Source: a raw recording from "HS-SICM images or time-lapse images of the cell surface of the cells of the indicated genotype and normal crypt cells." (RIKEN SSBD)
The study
The authors use high-speed scanning ion conductance microscopy to map living cell surfaces in organoid-derived cells from normal mouse intestinal crypts, mouse intestinal tumours with combinations of driver mutations, and human colon cancer lines (C3, C14, C45) with or without TGF-β. There is one recording per condition.

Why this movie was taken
It is the control without TGF-β for human line C14 (genotype unknown), the only unstimulated human recording; a TGF-β-stimulated C14 movie is its counterpart. A glass nanopipette measures height point by point, without contact or labels. Single top-down panel; colour is relative height, by the usual convention dark brown low, through gold, to white high. There are 20 frames, 28.8 s apart (listed interval), 0 to 547 s. No stimulus is given. Lateral and height scales are unknown; the field is inferred to be a membrane patch some micrometres wide. Images are interpolated from about 50 x 50 scan points, so fine detail is limited. Each frame appears levelled, hiding overall rise or fall. Frames are not aligned, so a whole-pattern shift may be drift. A faulty first scan was removed; white marks at the left edge of frame 9 (230 s) are a scan fault, and straight vertical streaks or steps and single-point specks are probably artefacts.
Question the movie was meant to answer (inferred): what is the surface relief of unstimulated C14 cells, and does it change over about 9 min?

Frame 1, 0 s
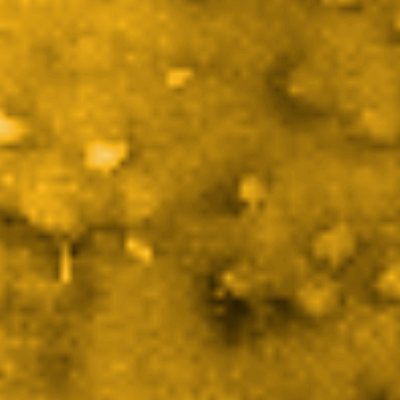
The subject is the surface of an unstimulated C14 human colon cancer cell, or of neighbouring cells if one of the grooves is a junction. The plasma membrane lies over a thin cortex of actin and myosin. In epithelial cells generally, actin bundles raise microvilli, branched actin drives ruffles, local detachment from the cortex lets pressure push out blebs, and contraction or endocytosis can draw membrane inward. Turnover of actin, over seconds to minutes, lets this relief be remodelled. The nanopipette reads height only, so the molecules behind each structure must be inferred. The recording asks how restless this surface is without added TGF-β, which in many epithelial cancers reorganises actin and promotes motility.

At the start, the cell has a gently undulating surface rather than a dense carpet of microvilli, though closely packed microvilli could be blurred away by the coarse sampling. A few isolated knobs stand out, two of them much taller than the rest; they are probably stubby protrusions, clustered microvilli or small blebs. The membrane also dips into a deep, irregular hollow flanked by rounded bumps, and into a shallower curved trough elsewhere; these could be folds, cortical indentations or cell borders. One height map cannot show which structures are growing, retracting or stable.

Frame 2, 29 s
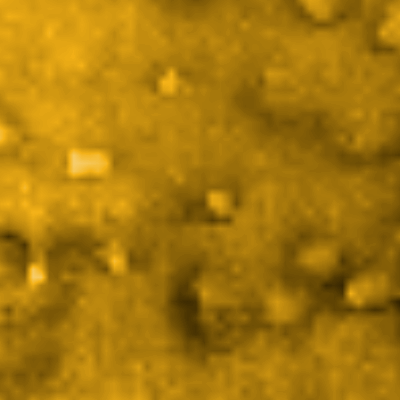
The C14 surface keeps its main structures over the first half-minute while reshaping the membrane between them. The isolated knobs, the tall one included, can be followed across the interval, so these protrusions outlast a single scan; blebs, which in other cells often expand and retract within a minute or two, are not excluded. Nearly everything has moved the same general way, which points mostly to drift. The displacements are unequal, though, so some spacings change; this could be local cortical flow or tilting protrusions, but drift during a point-by-point scan could do the same.

The clearest local change is in the deep hollow: its broad floor beside the rounded bumps becomes shallower and finely lumpy, leaving a narrower groove along one flank. The membrane there has probably been raised by actin assembly or relaxing cortical tension, or a neighbouring fold has spread over it. With only two maps, sampling differences on such steep relief could exaggerate this.

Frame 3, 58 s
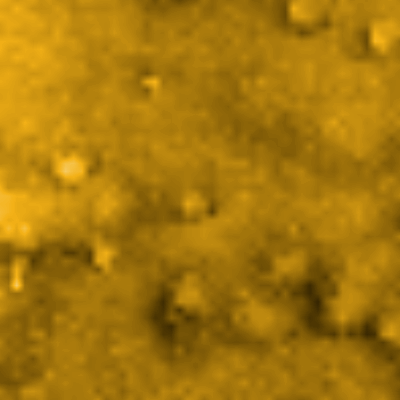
The C14 cell keeps its knobs and rounded bumps but deepens the membrane between some of them. Beside the two rounded bumps, the small pit seen at 29 s becomes a longer, wider trench that runs along the flank of a neighbouring swelling and nearly joins a second low strip at its base. Local actomyosin contraction could draw the cortex inward here, or the swelling could be pulling back from its neighbours; a cell border opening slightly would look similar. Relief this steep is also where coarse sampling is least reliable.

The older hollow still has its narrow groove and raised, lumpy floor, which supports real remodelling at 29 s rather than a one-scan error. The shared sideways shift continues, again unequal between structures, so drift remains the main explanation. The central knob looks lower and the tallest one more compact, but each spans only a few scan points, so retraction is not established.

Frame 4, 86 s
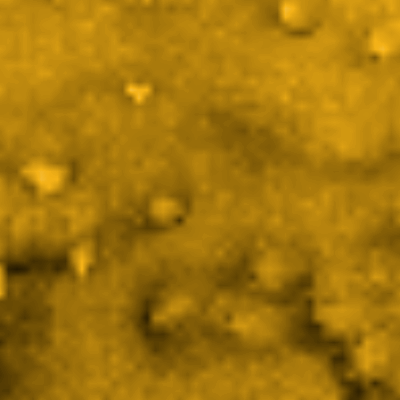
The C14 cell is extending one of its surface grooves while its knobs persist. The trench beside the rounded bumps and the low strip at its base now form a continuous, deep groove along the flank of the neighbouring swelling. The membrane between them has probably sunk under local cortical contraction, though a junction or fold opening slightly would produce the same line; its continuity makes a border between two cells, or two lobes of one, somewhat more plausible.

The curved trough near the tall knob also looks narrower and darker as the plateau above it loses height. Part of that plateau has left the field with the continuing drift, and levelling could change the contrast, so this is weaker evidence for contraction.

The central knob looks broader and taller again, still with its small pit alongside, so its lowering at 58 s was not lasting retraction. The tallest knob is wider with a lower peak; changes this small could be sampling.

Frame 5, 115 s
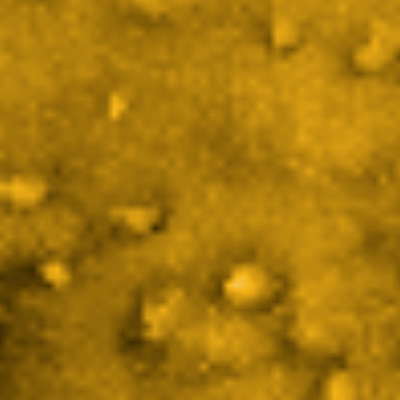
The C14 cell now produces its first clear, rapid outgrowth: after allowing for the continuing drift, one of the two rounded bumps, a low mound at 86 s, has swelled into a tall, smooth dome. It spans several scan points, so a single-point error is unlikely. Its roundness and rise within one interval fit a bleb, in which pressure pushes out membrane that has come away from the cortex; local actin assembly could also lift a bump this fast. In other cells, blebs stall and are pulled back over a minute or two as actomyosin rebuilds beneath them, so prompt retraction would favour that reading.

The neighbouring bump stays low and broad, so the swelling is local. The groove beside them has become shallower and less continuous, making the lasting border suggested at 86 s less secure and a changeable fold more plausible. The central knob keeps its adjacent pit, and the other knobs persist.

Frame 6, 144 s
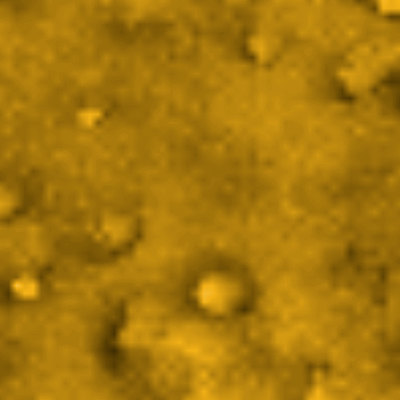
The C14 cell holds its dome rather than pulling it straight back: about half a minute after it appeared, the dome keeps nearly the same footprint, with one flank slightly lower. This fits a bleb that has stopped expanding, perhaps as actin rebuilds beneath its membrane, but an actin-supported bump would also persist. The low moat around it is now wider and more complete, so the cell may be drawing in membrane at its base, although scanning beside such steep relief can exaggerate a ring.

The central knob loses height while its pit lengthens into a crescent around its flank, opening onto a shallow basin. The knob may be sinking as the cortex around it contracts; its earlier dip and recovery make lasting retraction uncertain. The compact knob nearby stays tall, so this lowering is local. Continuing drift carries most structures together and brings another raised feature into the field, which is not new growth.

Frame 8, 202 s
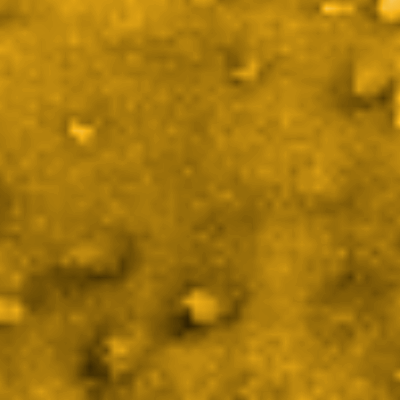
The C14 cell is now probably drawing its dome back in. The dome is slightly flattened at 173 s, then smaller, lower and angular at 202 s, about a minute and a half after it appeared. This slow decline after a rapid rise strengthens the bleb reading: in other cells, actin rebuilds under the detached membrane and myosin pulls it back over 1–2 min [PMC4632591]. Actin disassembly in a protrusion would look similar. The moat is no longer a ring but a deep pit on one flank, so any contraction is probably uneven, although steep edges are read least reliably.

The central knob does not simply go on sinking. At 173 s it is round again and as tall as before its dip at 144 s; by 202 s it has spread into a low ridge while its crescent deepens and lengthens toward the compact knob. Either the cortex there is contracting in bouts or so small a knob is unevenly sampled, so lasting retraction is still not shown. The plateau beside the older groove also loses height, though levelling could contribute. Drift is carrying the compact knob out of the field and new relief in at the opposite edges.

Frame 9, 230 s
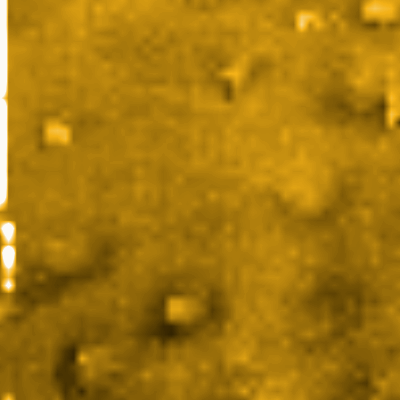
The C14 cell now appears to raise a broad, low swelling on the open membrane away from the grooves. A faint rise at 202 s has become a wider, higher mound with a rounded margin, even after allowing for drift. It spans many scan points, so pixel noise is unlikely. Pressure may be lifting a weakened patch of cortex, or actin may be assembling beneath it; its gentle slope looks less like a discrete bleb than the earlier dome did, and levelling could exaggerate it.

The dome goes on shrinking, but from one side: part of it keeps its height while the rest slopes away, so its raised footprint is about a quarter smaller, and the pit at its base is a little deeper. Retraction has therefore become uneven rather than stopped. Cortex rebuilt first under one flank of a bleb could give this, but so could piecemeal loss of actin from a supported protrusion. The central knob remains a low, slightly broader mound and part of its crescent is shallower, so its sinking has slowed. The white marks at the edge are the scan fault, not protrusions.

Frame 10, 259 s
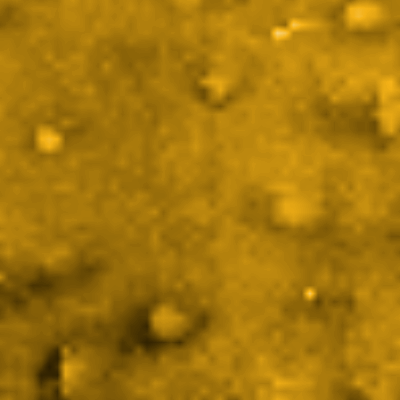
The C14 cell gathers its new swelling into a compact, rounded bump. At 230 s it was broad and gently sloping; now its margins are steeper, its apron has shrunk and a shallow low ring has formed at its base. This revises my view that it looked unlike a discrete bleb. Pressure-driven membrane detachment and focused actin assembly both remain possible, but an early collapse would have flattened it.

The older dome pauses over this interval: its uneven top evens out into a rounded cap of similar width and overall bulk, though with a lower peak. It now stands at about half its height on first appearing. The pit at its base widens along one flank, perhaps as cortex contracts there, although steep edges are read poorly. Persistence for nearly two and a half minutes is longer than the 1–2 min retraction usual for blebs [PMC4632591], which makes an actin-supported bump or an unusually slow bleb more likely than a simple bleb cycle.

The former central knob almost merges with the surrounding membrane, and its crescent breaks into separate lows, so it is probably subsiding. The isolated bright point is probably a scan error.

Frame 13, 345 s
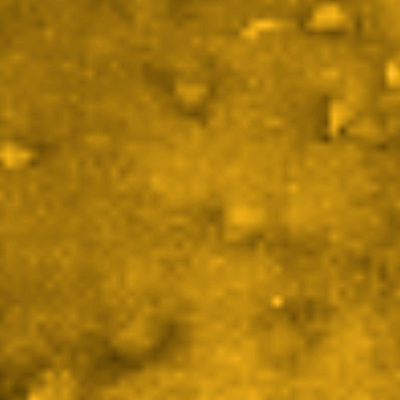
The C14 cell has now almost completely taken back its older dome. The cap shrinks and lowers by 288 s, is barely raised by 317 s and is a broad, low mound at 345 s, while the pit around it shallows to a crescent. Subsidence came almost four minutes after the dome's abrupt rise. This reopens the bleb reading I had set back at 259 s: myosin could be pulling in a slow bleb, though disassembly of supporting actin fits equally well.

The newer bump does not follow it down at first. It becomes sharper-edged at 288 s as low membrane deepens around its base, keeps about the same height to 317 s, and is lower and smaller by 345 s but still stands, so the two outgrowths are regulated locally.

At a ridge elsewhere, the adjoining hollow fills to a narrow slit as the crest briefly peaks at 317 s, then drops to a wedge; membrane may be redistributing across a fold, but steep relief is poorly sampled. The isolated bright point reappears roughly where drift would carry it, so it may be a thin protrusion that was missed between, not a scan error.

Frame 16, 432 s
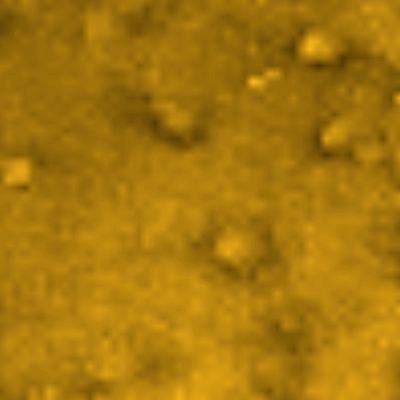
The C14 cell has finished taking back its older dome: the low mound shrinks at 374 s, is almost level by 403 s, and its crescent-shaped pit has largely filled by 432 s. As the pit goes too, whatever tension drew membrane down there has probably relaxed; whether the cortex beneath is fully rebuilt cannot be seen.

Elsewhere two protrusions recover. A long-lived knob beyond the newer bump sinks almost level at 374 s, then re-forms in the same place by 403 s inside a deepened crescent of low membrane, and persists at 432 s. A protrusion site can therefore empty and refill within a minute, as if its cortex kept a local bias to protrude. The newer bump near the middle of the patch is taller and rounder at 374 s, with a ring of low membrane, then softens by 432 s. Renewed pressure or actin assembly could explain this, so its decline at 345 s was not final retraction.

A thin ridge moves about twice as far as its neighbours over three successive maps and again shows two peaks, as it did at 259 and 288 s. Drift alone does not readily explain its travel; it may be a sliding ruffle or a row of microvilli, which move by actin treadmilling in other epithelial cells. The repeated two-peaked form may only be uneven sampling of a narrow crest. The wedge-shaped ridge elsewhere rounds up.

The isolated bright point is absent from all three new maps, which makes the standing thin protrusion I suggested less likely.

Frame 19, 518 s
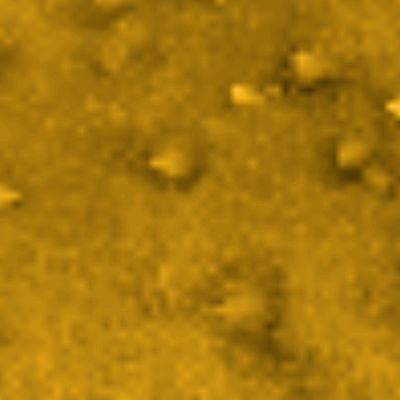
The C14 cell is shifting part of its surface relative to the rest. The bump near the middle and the knob that re-formed by 403 s move two to three times as far as the other knobs over the last two intervals, bringing the bump to the edge of a hollow. Cortical flow could carry them. Drift during scanning can distort spacing, but structures lying close to them along either scan direction do not share the shift, so drift alone is a poor explanation.

The bump itself broadens at 461 s, narrows and rises at 489 s, and is low and ragged by 518 s, so its recovery was temporary, although these ups and downs are small. The re-formed knob instead grows and by 518 s has a pointed flank, as if actin were being added there.

The two peaks of the thin ridge rejoin as a low crest at 461 s; one end then rises at 489 s and thickens by 518 s. The same end was also tall at 403 s, so height may be returning to a favoured site, where actin assembles or microvilli cluster, though so narrow a structure is coarsely sampled. The ridge now broadly keeps pace with the nearby bump instead of outrunning it, so its sliding has probably paused.

A bump near the field's edge becomes compact as its basal pit deepens, perhaps through local contraction.

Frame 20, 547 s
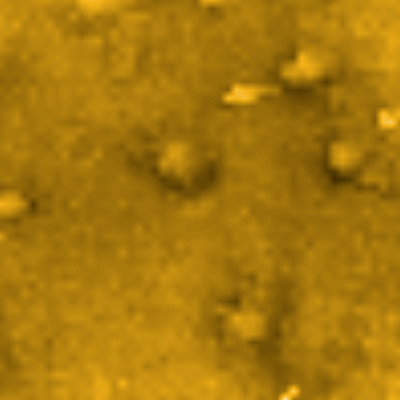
The C14 cell keeps redistributing membrane locally to the end, without any coordinated surge. The thin ridge stays tall at its peak, but its small satellite joins it as a continuous tail reaching toward the neighbouring bump, which spreads a lobe the same way. The gathering at 518 s was therefore incomplete, and actin may be bridging the two, though the link is only about a scan point wide.

The ragged bump at the hollow's edge becomes compact. The re-formed knob loses its pointed flank, rounds up and is now taller than at any time since it re-formed, as the crescent at its base deepens; local contraction beside a refilled protrusion would fit. The small mound beside the bump near the field's edge flattens. Sideways spacings now close up smoothly across the patch, as scan distortion would do, yet the bump at the hollow again travels past neighbours that hold still, so flow remains possible there.

Over nine minutes, this unstimulated surface raised and withdrew individual bumps within minutes, let at least one knob sink and re-form in place, and kept others. Whether TGF-β changes that turnover needs the counterpart movie.

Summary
The C14 cell keeps a gently undulating surface and remodels it locally. Membrane over an actin–myosin cortex can be raised by internal pressure or actin assembly and lowered by contraction or disassembly; height alone cannot tell these apart. At 0–86 s knobs persist while the grooves between them change shape. By 115 s a low mound has swelled into a dome within one scan interval. The dome then declines in steps: little changed at 144 s, smaller at 202 s and again at 230 s, steady to 259 s, and almost level by 403 s; its basal pit has largely filled by 432 s. The central knob dips at 144 s, recovers at 173 s and flattens by 259 s. A second swelling appears by 230 s, becomes compact by 259 s, then fluctuates modestly. Another long-lived knob sinks almost level at 374 s, re-forms in place by 403 s and is tall again by 547 s. A thin ridge outruns its neighbours from 345 to 432 s, then stands tall at one end at 489–547 s. Drift replaces about two-thirds of the original patch, so the first and last maps show largely different membrane.

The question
The movie answers it partly. The unstimulated surface is mostly smooth at this sampling, with scattered knobs and bumps, shallow troughs and some deeper pits (0 s), and no visible dense carpet of microvilli. It does change: the dome's rise and loss (86, 115, 202, 345 and 403 s), the second bump's appearance (202 to 259 s) and the knob's loss and return (317, 374, 403 and 547 s) exceed what rigid drift explains. Other knobs last for minutes, so turnover is local. Missing scales prevent measuring heights or speeds, levelling hides overall rise or fall, and coarse sampling could miss microvilli. One recording cannot represent C14 cells generally or show a TGF-β effect.

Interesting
1. The dome rose within 29 s but took almost five minutes to level, longer than the 1–2 min retraction usual for blebs [PMC4632591]. This could be a bleb with slow cortical repair, or an actin-supported bump. The asymmetry is fairly secure, the mechanism is not. Image membrane, F-actin and myosin II alongside height; test blebbistatin and osmotic shifts.

2. Lows repeatedly border raised bumps, and the dome's pit filled as it subsided. Protrusion and local contraction may be coupled, or membrane borrowed from nearby. Confidence is low to moderate, because the lows favour the same side of the bumps, and the TGF-β recording shares part of that bias, as a pipette lag would produce. Reverse and rotate the scan, sample more finely, and look for basal myosin.

3. Some structures move relative to the rest: the thin ridge outran its neighbours (345–432 s), and the second bump and a knob later did the same (461–518 s). These shifts fit neither scan direction, so drift alone is unlikely; cortical flow, a sliding ruffle or clustering microvilli could explain them. Confidence is low to moderate for the movement and low for the cause. The ridge's splitting is weaker still, because its two-peaked form came and went from 259 s and may be sampling. Scan faster and finer with ezrin and actin reporters, then inhibit Arp2/3 or formins.

